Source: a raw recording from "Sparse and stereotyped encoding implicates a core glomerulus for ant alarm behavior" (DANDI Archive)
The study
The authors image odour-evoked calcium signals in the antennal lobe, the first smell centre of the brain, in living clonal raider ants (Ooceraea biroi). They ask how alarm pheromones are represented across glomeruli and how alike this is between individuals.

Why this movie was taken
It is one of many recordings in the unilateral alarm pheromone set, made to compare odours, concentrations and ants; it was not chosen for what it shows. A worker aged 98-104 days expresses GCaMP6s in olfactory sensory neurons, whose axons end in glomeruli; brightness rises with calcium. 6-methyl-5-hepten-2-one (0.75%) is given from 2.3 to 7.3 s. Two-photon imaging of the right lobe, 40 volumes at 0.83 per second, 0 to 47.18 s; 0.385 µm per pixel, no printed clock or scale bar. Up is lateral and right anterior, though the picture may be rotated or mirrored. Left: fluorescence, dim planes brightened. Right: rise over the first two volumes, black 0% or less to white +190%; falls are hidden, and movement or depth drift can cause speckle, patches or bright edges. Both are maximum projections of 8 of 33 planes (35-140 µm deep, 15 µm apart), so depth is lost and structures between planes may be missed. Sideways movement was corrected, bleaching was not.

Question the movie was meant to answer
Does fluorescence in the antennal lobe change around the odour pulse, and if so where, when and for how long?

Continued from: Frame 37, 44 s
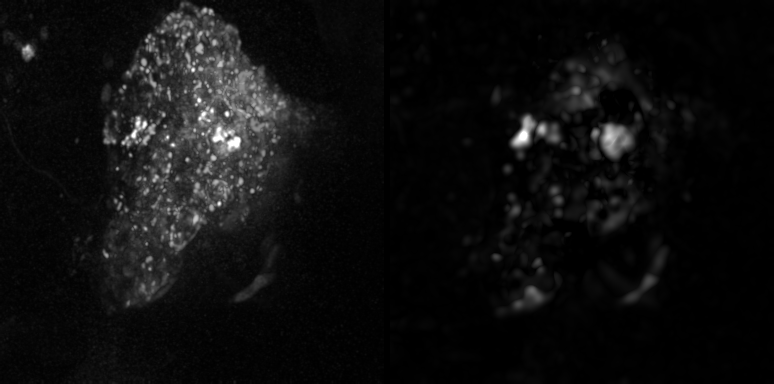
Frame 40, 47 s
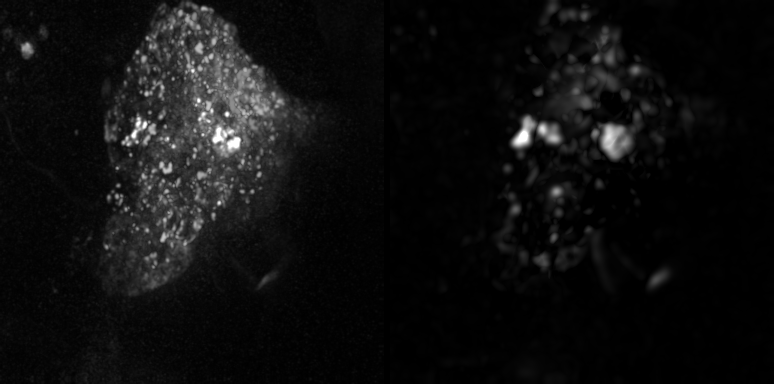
Sensory axons are still driving all three glomeruli when the recording ends, about 28 s after their abrupt rise, so the full duration of this activity is unknown. The posterior glomerulus keeps its strong GCaMP6s rise and lateral lobe in every volume, while the strand outside the lobe goes from a limb to a short piece, a faint loop and a short piece again. At about 135% it is at most slightly above its level at 29 to 35 s, so input there has held without clear decline instead of stepping up. The two-part neighbour strengthens modestly, and the anterior-central glomerulus dips slightly at 46 s and refills, so neither is clearly waning.

The medial-tip patch disappears by 46 s, which again fits displaced tissue. A compact central spot brightens at 45 s and persists, possibly a few active terminals, but it does not fill a glomerulus.

The clearest response is therefore selective and sustained. It becomes strong about 12 s after the stated odour offset, but the posterior glomerulus was probably weakly active from about 10 s. Slow build-up after the odour, late odour arrival and spontaneous firing remain possible, so this recording alone cannot tie it to the ketone.

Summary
Olfactory sensory axons carry odour signals from the antenna to glomeruli, where firing admits calcium and brightens GCaMP6s. During the stated odour pulse (2.3-7.3 s), no glomerulus was convincingly driven. Scattered arcs and patches, including the medial-tip rise at 15 s, came and went with structures outside the lobe, so the brain was probably moving in depth. From about 10 s, however, a posterior glomerulus was probably weakly active: its rise reached about 50% at 11 s and stayed visible at 17 s while the rest of the lobe faded.

Between 18 and 19 s, GCaMP6s rose abruptly to about 100-120% in an anterior-central glomerulus and the posterior one and, less strongly, in the posterior one's small neighbour. The view also shifted then, so the step may be partly exaggerated, but at matched pre-odour views all three sites were clearly brighter. The first two stayed raised until the recording ended at 47 s. The neighbour nearly vanished at 23 and 36 s but returned. Most shared dips reversed within a few volumes, and the deepest came with a changed view, as expected from movement over continued input. Lasting calcium entry into a few receptor-specific axon populations is the likeliest cause, while most of the lobe showed no lasting rise.

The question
Partly answered. Fluorescence changes clearly and locally, in two glomerulus-sized sites and probably a third, strongly from about 19 s to at least 47 s and weakly at the posterior site from about 10 s. The frames at 23, 30 and 47 s show the strong sites, whereas those at 0 and 15 s lack this pattern. No clear response appears during the pulse, though depth movement from 2 to 17 s could hide one.

A second trial of this ketone in the same ant shows the same three sites rising sooner, the posterior by about 6 s and all three by 10 s, and lasting beyond 30 s. A different alarm odour, 4-methyl-3-heptanone, instead raises mainly a more lateral glomerulus in this ant. An odour response is therefore more likely than spontaneous firing, and the late strong rise here may reflect movement, slow build-up or late odour arrival. Blank-air trials and measured odour arrival would be needed to settle it.

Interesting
1. The signal lasts at least 28 s after the strong rise without clear decline. I am fairly sure of the persistence, but unsure of its cause: lingering odour, slowly adapting receptors, or calcium release from stores, since fly sensory terminals can stay raised for over 60 s after a 5 s odour (PMC3226658). A photoionisation detector at the antenna, antennal recordings and longer imaging would separate these.

2. Dips in the posterior and anterior-central sites do not always coincide; at 42 s the anterior-central one dims while the posterior one is strong. Tilt of the brain is likelier than separately regulated input. Confidence is low to moderate. Faster, finely spaced volumes with a calcium-insensitive red marker would test it. They would also show whether the posterior spot and its neighbour, about 10 µm apart, are two glomeruli or one.

3. Active anterior-central terminals often form a ring of bright clumps around a dimmer centre, so axons may occupy mainly the outer glomerulus. Two other ants show a similar ring in a similar place. Confidence is moderate for the pattern, but low for the anatomy because section depth varies. Electron microscopy or high-resolution imaging of labelled axons with a synaptic marker could resolve it.

